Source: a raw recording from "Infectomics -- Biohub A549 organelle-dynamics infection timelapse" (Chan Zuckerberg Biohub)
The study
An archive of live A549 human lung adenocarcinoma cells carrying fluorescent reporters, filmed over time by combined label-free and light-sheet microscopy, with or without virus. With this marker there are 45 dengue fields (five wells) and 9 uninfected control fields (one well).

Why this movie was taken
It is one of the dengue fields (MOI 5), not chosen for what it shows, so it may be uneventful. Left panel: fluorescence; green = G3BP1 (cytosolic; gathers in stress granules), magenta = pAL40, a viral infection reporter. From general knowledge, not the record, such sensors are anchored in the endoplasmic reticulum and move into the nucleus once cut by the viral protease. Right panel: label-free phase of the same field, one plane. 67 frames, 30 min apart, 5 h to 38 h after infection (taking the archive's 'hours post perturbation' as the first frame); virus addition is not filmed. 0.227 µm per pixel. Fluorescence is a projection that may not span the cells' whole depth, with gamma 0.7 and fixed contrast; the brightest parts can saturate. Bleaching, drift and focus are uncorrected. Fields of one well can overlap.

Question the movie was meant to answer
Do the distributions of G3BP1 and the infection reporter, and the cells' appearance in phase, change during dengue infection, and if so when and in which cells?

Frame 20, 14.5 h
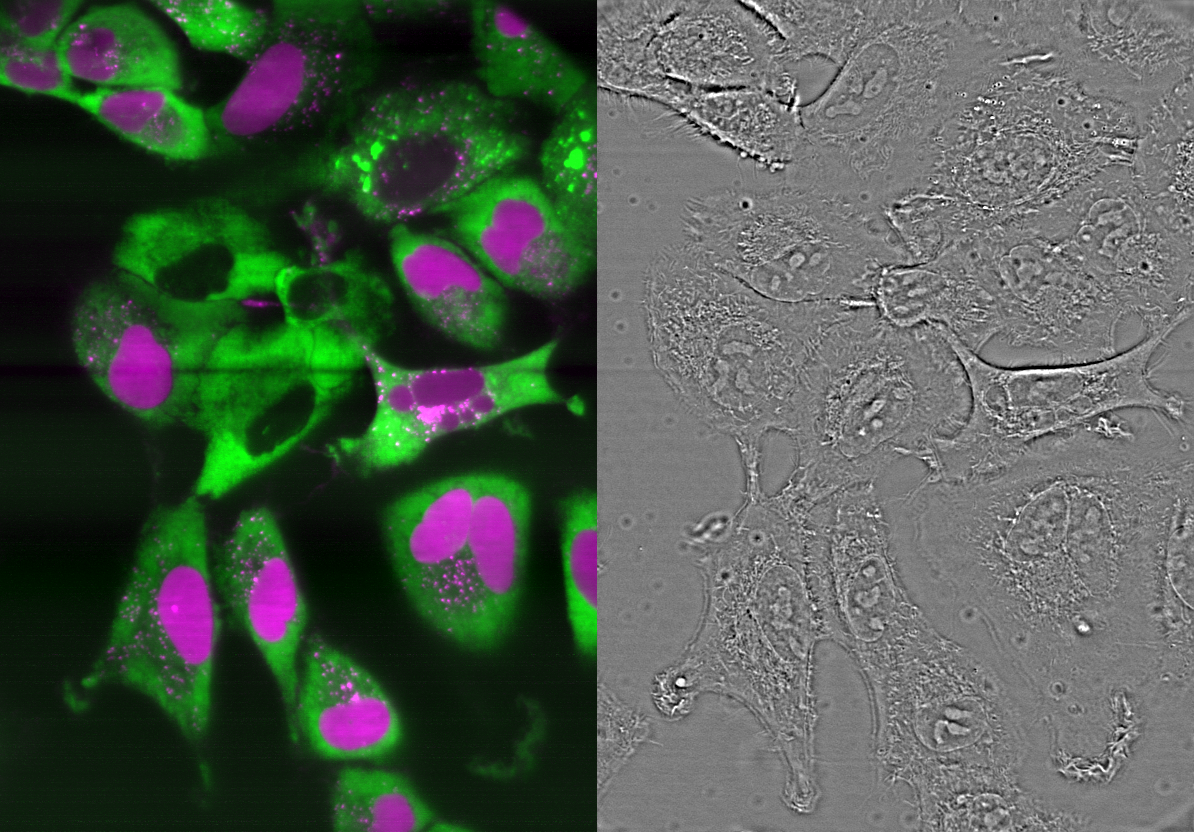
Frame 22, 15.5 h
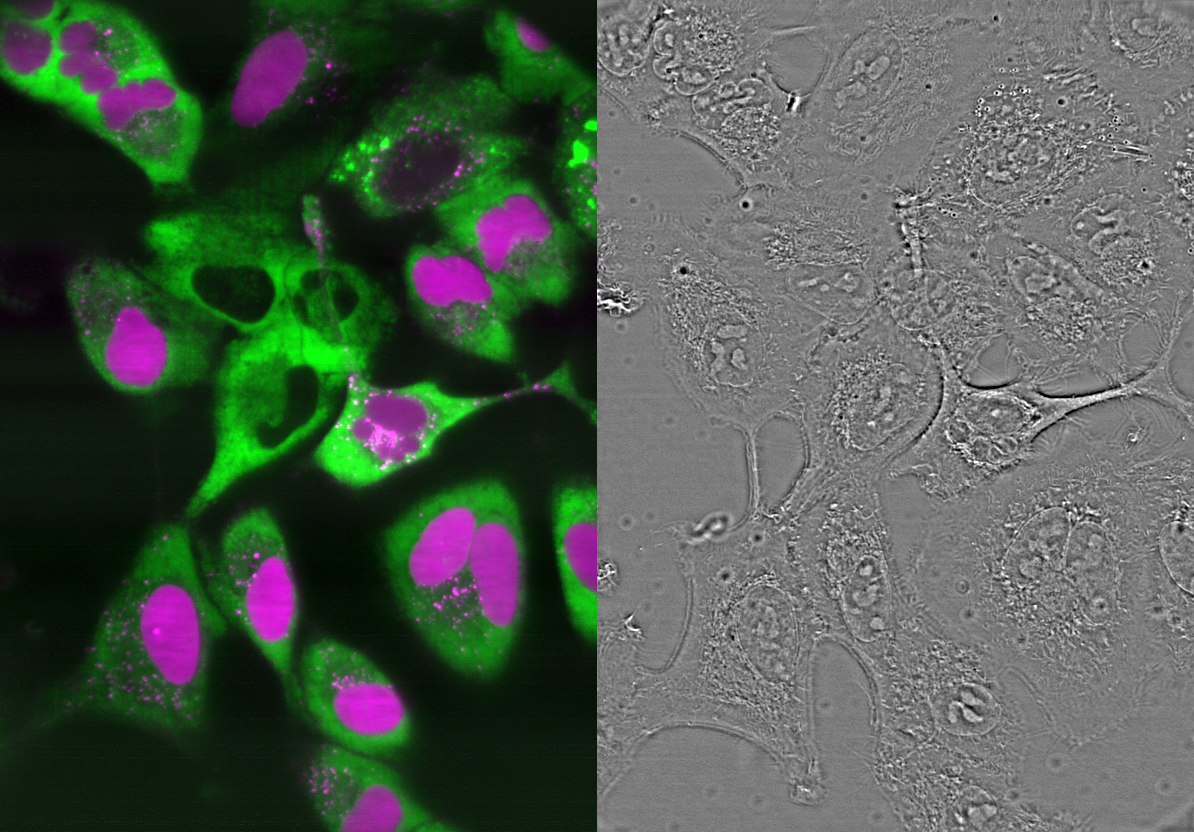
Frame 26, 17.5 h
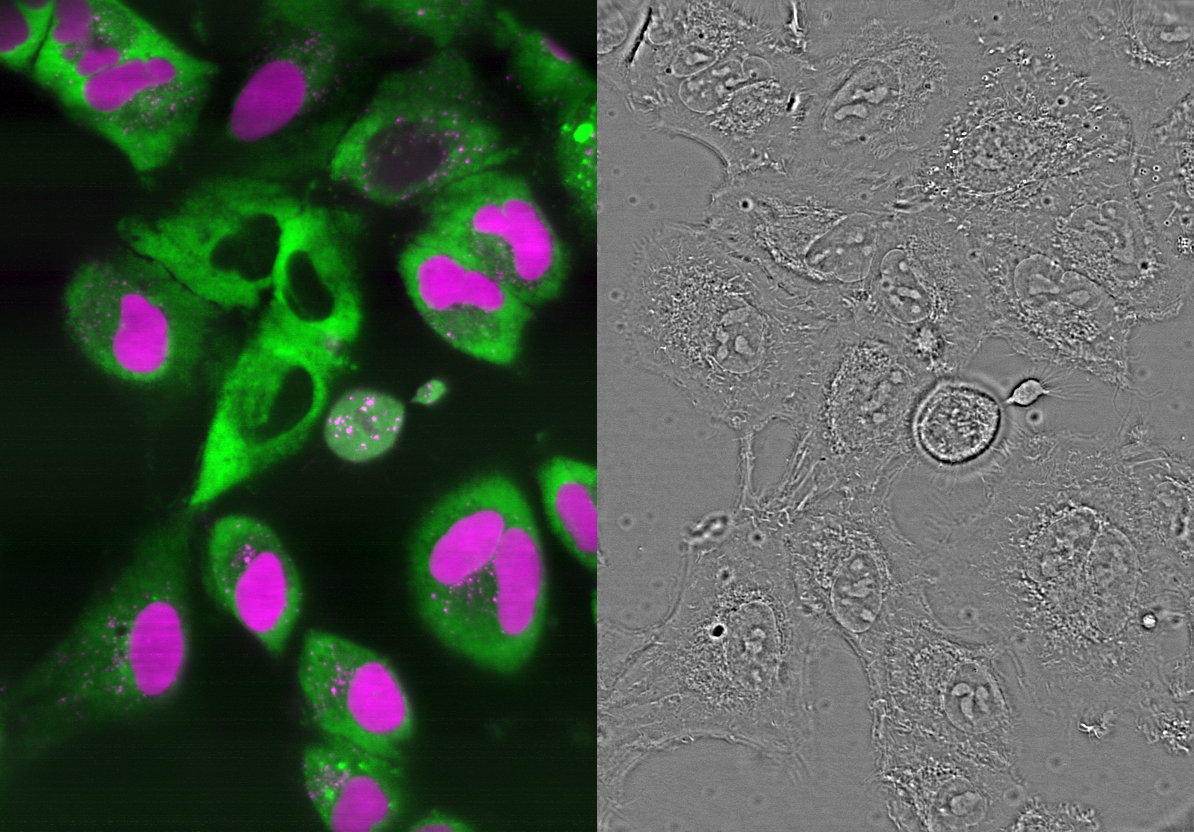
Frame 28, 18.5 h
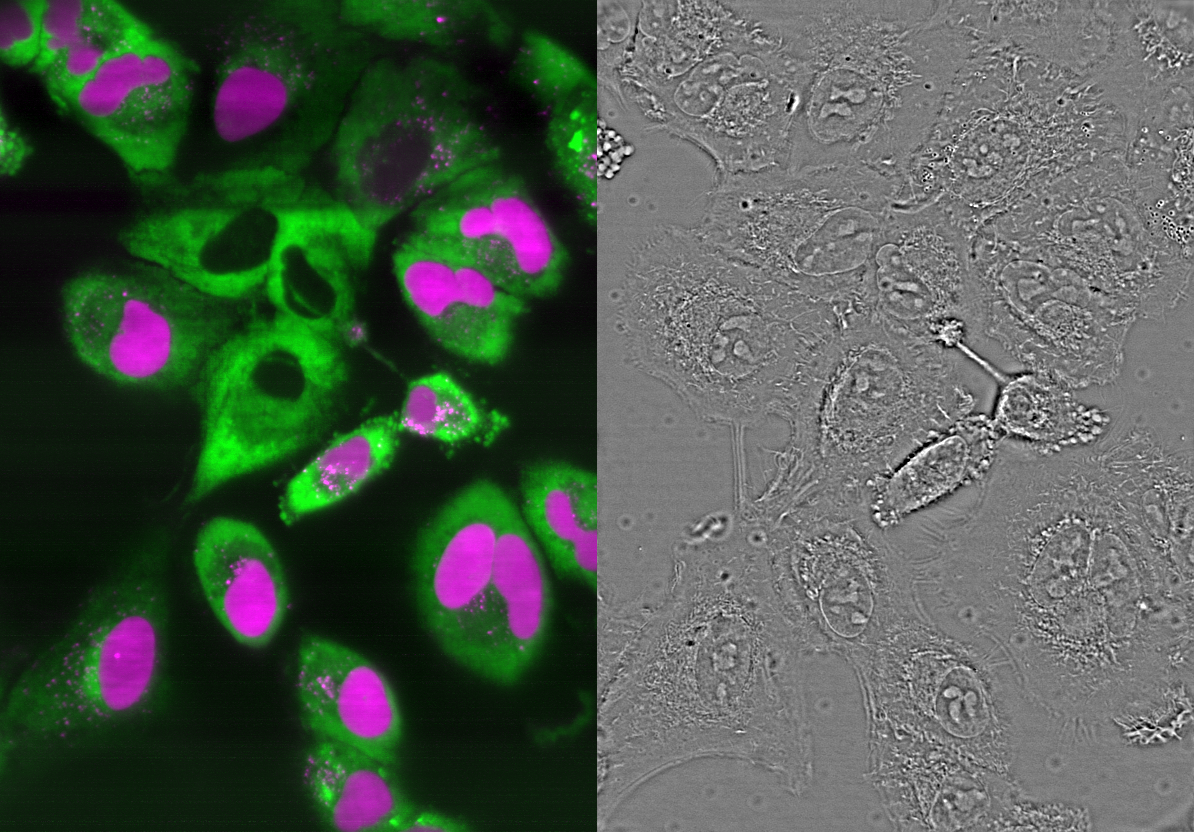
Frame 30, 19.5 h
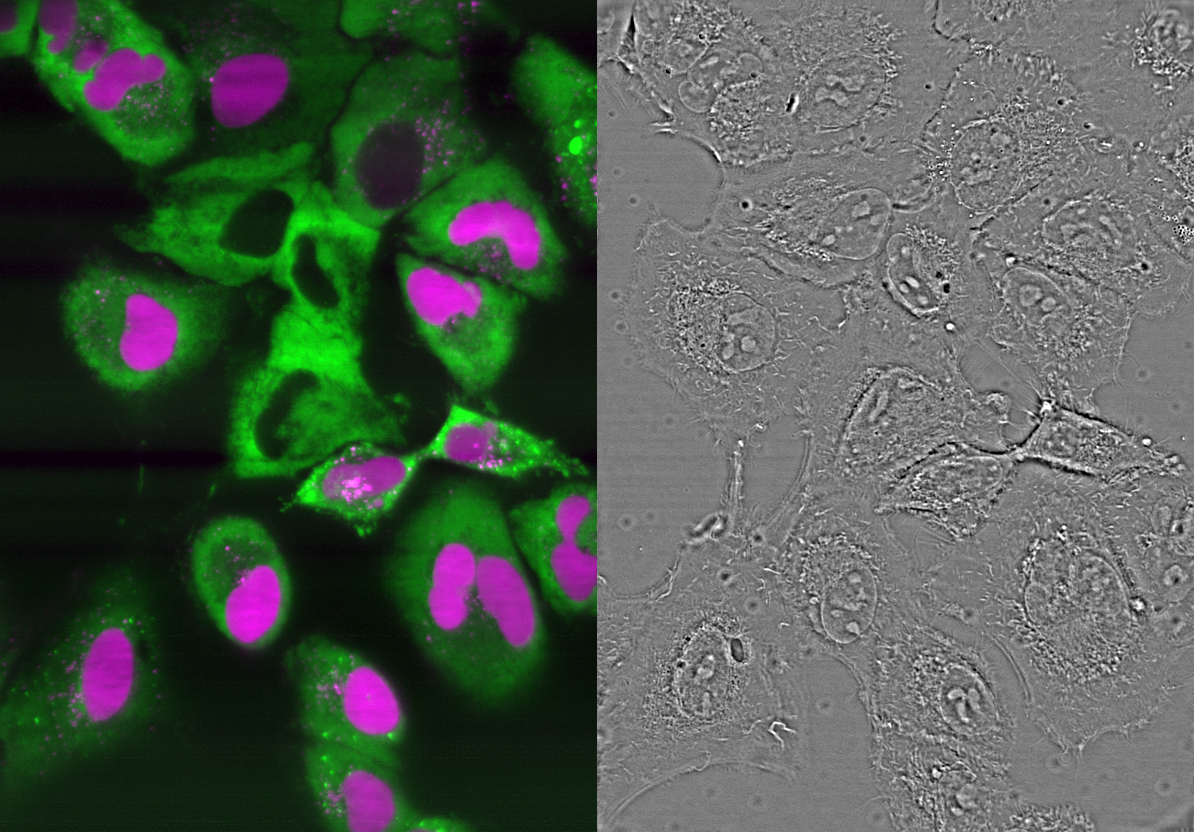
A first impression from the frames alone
Smooth nuclei become notched or C-shaped hours after division, during interphase. The sister pair has mostly oval nuclei at 14-15 h. They become notched from about 15.5-17 h and strongly lobed or C-shaped by 18-20 h. The tripolar survivor is smoothly oval at 25.5-27.5 h, notched by 29.5 h and C-shaped by 31-33.5 h, with no division in between. This weakens the notes' view that faulty nuclear re-formation after mitosis explains the shapes. Related flaviviruses are known to build juxtanuclear membrane and cytoskeletal compartments that deform nuclei. A growing dengue compartment or displaced centrosome region could therefore be pressing on the nucleus, but that is inference. Uninfected A549 cells also have lobed nuclei, so the progression over time is what needs comparing.

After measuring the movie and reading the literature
Nuclei become notched hours after division; cause untested
In one dengue movie, three nuclei became notched after cell division, one of them after hours as a smooth oval, and later eased at least partly or for a time; uninfected cells also have notched nuclei, but too few were followed to say whether the virus matters.

The cause of these notches could not be tested. The movies carry no viral, centrosome or Golgi marker, only a projection is available, and daughters of the other dengue fields were not followed by hand. What can be said is about shape.

In this movie 3 of 3 named nuclei became less convex after division. The surviving daughter of the tripolar division is the clear case: a smooth oval (solidity 0.98) from 25.5 to 28 h, C-shaped (0.82) by 31 h, with no division in between. For it, faulty re-formation after mitosis is a poor account, as the reader argued. The upper sister went from 0.95 to 0.81 between 13.5 and 18 h. Its sister changed only modestly, and both already had a flattened side facing the granular reporter cluster at 13.5-14 h, so their start was not cleanly smooth.

The reader missed that the notches ease. The upper sister reached 0.97 at 21.5 h, the lower 0.97-0.98 by 23-24 h, and the survivor 0.91-0.94 from 34.5 h. This is partial or temporary: the survivor stayed concave and the lower sister was visibly notched again by about 29.5-35.5 h.

Uninfected cells also have notched nuclei facing the same cluster. Of four daughters traced in A1_002000, two were waisted or bean-shaped within about an hour of division, one dipped to about 0.87 and returned, and one stayed oval. So notching and easing need no virus. But none of these four, nor a further pair watched for 5 h, repeated the survivor's deep late C. Automatic tracks found 9 onsets in 909 dengue nucleus-hours and 4 in 180 uninfected; they miss visible cases and control outlines are noisy, so this does not prove equality. Two per-frame trends go against an ordinary reading: notched outlines rise in the main field (small samples) and fall in uninfected A1_002000.

I put ordinary remodelling around the juxtanuclear centre at about 50%, a viral compartment at about 30%, and rotation of a bent nucleus in the projection at about 12%. The identity of the centre is inference. The viral rival has good precedent: Zika-infected cells typically have bean-like nuclei beside the viroplasm (PMC8699624), and dengue gathers vimentin near the nucleus (PMC12968617). What is left as new is a small dengue time course, three nuclei in one movie. The record has no paper.

Deciding it needs a nuclear marker shared by infected and uninfected cells, z-stacks, and dsRNA or NS3 with centrosome and Golgi staining, scored against time since division.

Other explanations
1. Dengue replication compartment or viral aggresome indents the nucleus: about 30%. For: published bean-like nuclei beside the Zika viroplasm; vimentin gathers near the nucleus in dengue; the upper sister's notch deepens as its nuclear reporter rises (0.40 at frame 18 to 0.82 at 27); the deep late C was not matched in 6 uninfected daughters. Against: the notch closes with the reporter still high (0.84 at 33); in the survivor the reporter was already high (0.43) for 3 h with a smooth nucleus and did not rise during notching (0.36-0.42). Reporter level does not measure a compartment, so neither point decides.
2. Rotation of a bent nucleus in the projection: about 12%, untestable without z.
3. Faulty nuclear re-formation at mitosis: about 5% for the survivor, which was smooth for at least 2.5 h. More possible for the sisters, which were already slightly concave at frames 18-19, and for the tripolar sister notched at birth.
4. Stress or shrinkage before death: about 3%. Area falls by roughly a quarter, but the cell survives to 38 h.

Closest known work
Nearest: PMC8699624 (opened at passages): in Zika infection 'the nucleus is typically distorted into a concave bean-like shape adjacent to the viroplasm', which associates with centrosome, Golgi and microtubules. Same: concave nucleus beside a juxtanuclear centre. Different: Zika, stained viroplasm. Left as new: only a dengue time course in A549 in which notches open after division and ease later, in 3 nuclei, with no proof of a viral cause.
PMC13288479 (opened at passages): West Nile and Zika vesicles cluster at the microtubule-organising centre in A549 cells in a vimentin cage; no match for kidney, bean, indent, concave or deform.
PMC12968617 (opened at passages): dengue gathers vimentin near the nucleus with Env in U2OS cells; no nuclear shape in passages returned.
PMC10754076 (opened at passages): Zika ER clusters converge at the nucleus independently of microtubules; no nuclear shape in passages returned.
PMC10308086 (abstract opening only): nuclear shapes arise from cumulative post-mitotic deformation from a rounded start; supports the ordinary reading.
PMC7290758 (abstract opening only): Golgi compact in G1 and looser in S/G2; a lead, not tested.

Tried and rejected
- Green-hole segmentation by filling and the first component-tree score: overlays showed gaps or cytoplasm taken as nuclei. Later scoring is good for magenta nuclei, only fair for uninfected ones.
- Per-frame fraction with solidity below 0.88, not used as proof because outlines differ and the same nuclei recur. Dengue magenta outline, bins with n of 50 or more: main 0.06, 0.19, 0.15, 0.17, 0.11; A2 0.16, 0.17, 0.11, 0.29, 0.18; B1 0.21, 0.22, 0.25, 0.14, 0.16. Dengue green outline (n=7-21): main 0.06 to 0.43, B1 0.14 to 0.53, A2 0.10 to 0.40 without steady trend. Uninfected green: A1_002000 0.45 falling to 0.15; A1_001002 0.10-0.19; A1_000000 0.14-0.31. The main-field rise and the A1_002000 fall go against my reading.
- Onset rates, per 100 nucleus-h: dengue 0.5, 0.3, 1.7; uninfected 3.2, 0.0. Weak: the detector caught the survivor but missed the upper sister, and 3 of 4 uninfected events were not inspected. Control outline noise inflates the uninfected rate.
- Notch green relative to ring: dengue 1.01, 0.77, 0.75; uninfected 0.66, 0.63, 0.67, 0.92. No dengue-specific exclusion seen.
- The late uninfected daughter's dip at frames 48-58 is a magenta spot fused to an oval nucleus, not a notch. Part of the 0.87-0.88 dip in the other daughter (frame 29) includes a granule in the contour, although a bean shape is visible at frame 27.
- My earlier wording that all three nuclei recover, and that uninfected cells show similar late notches, was too strong and is narrowed here.

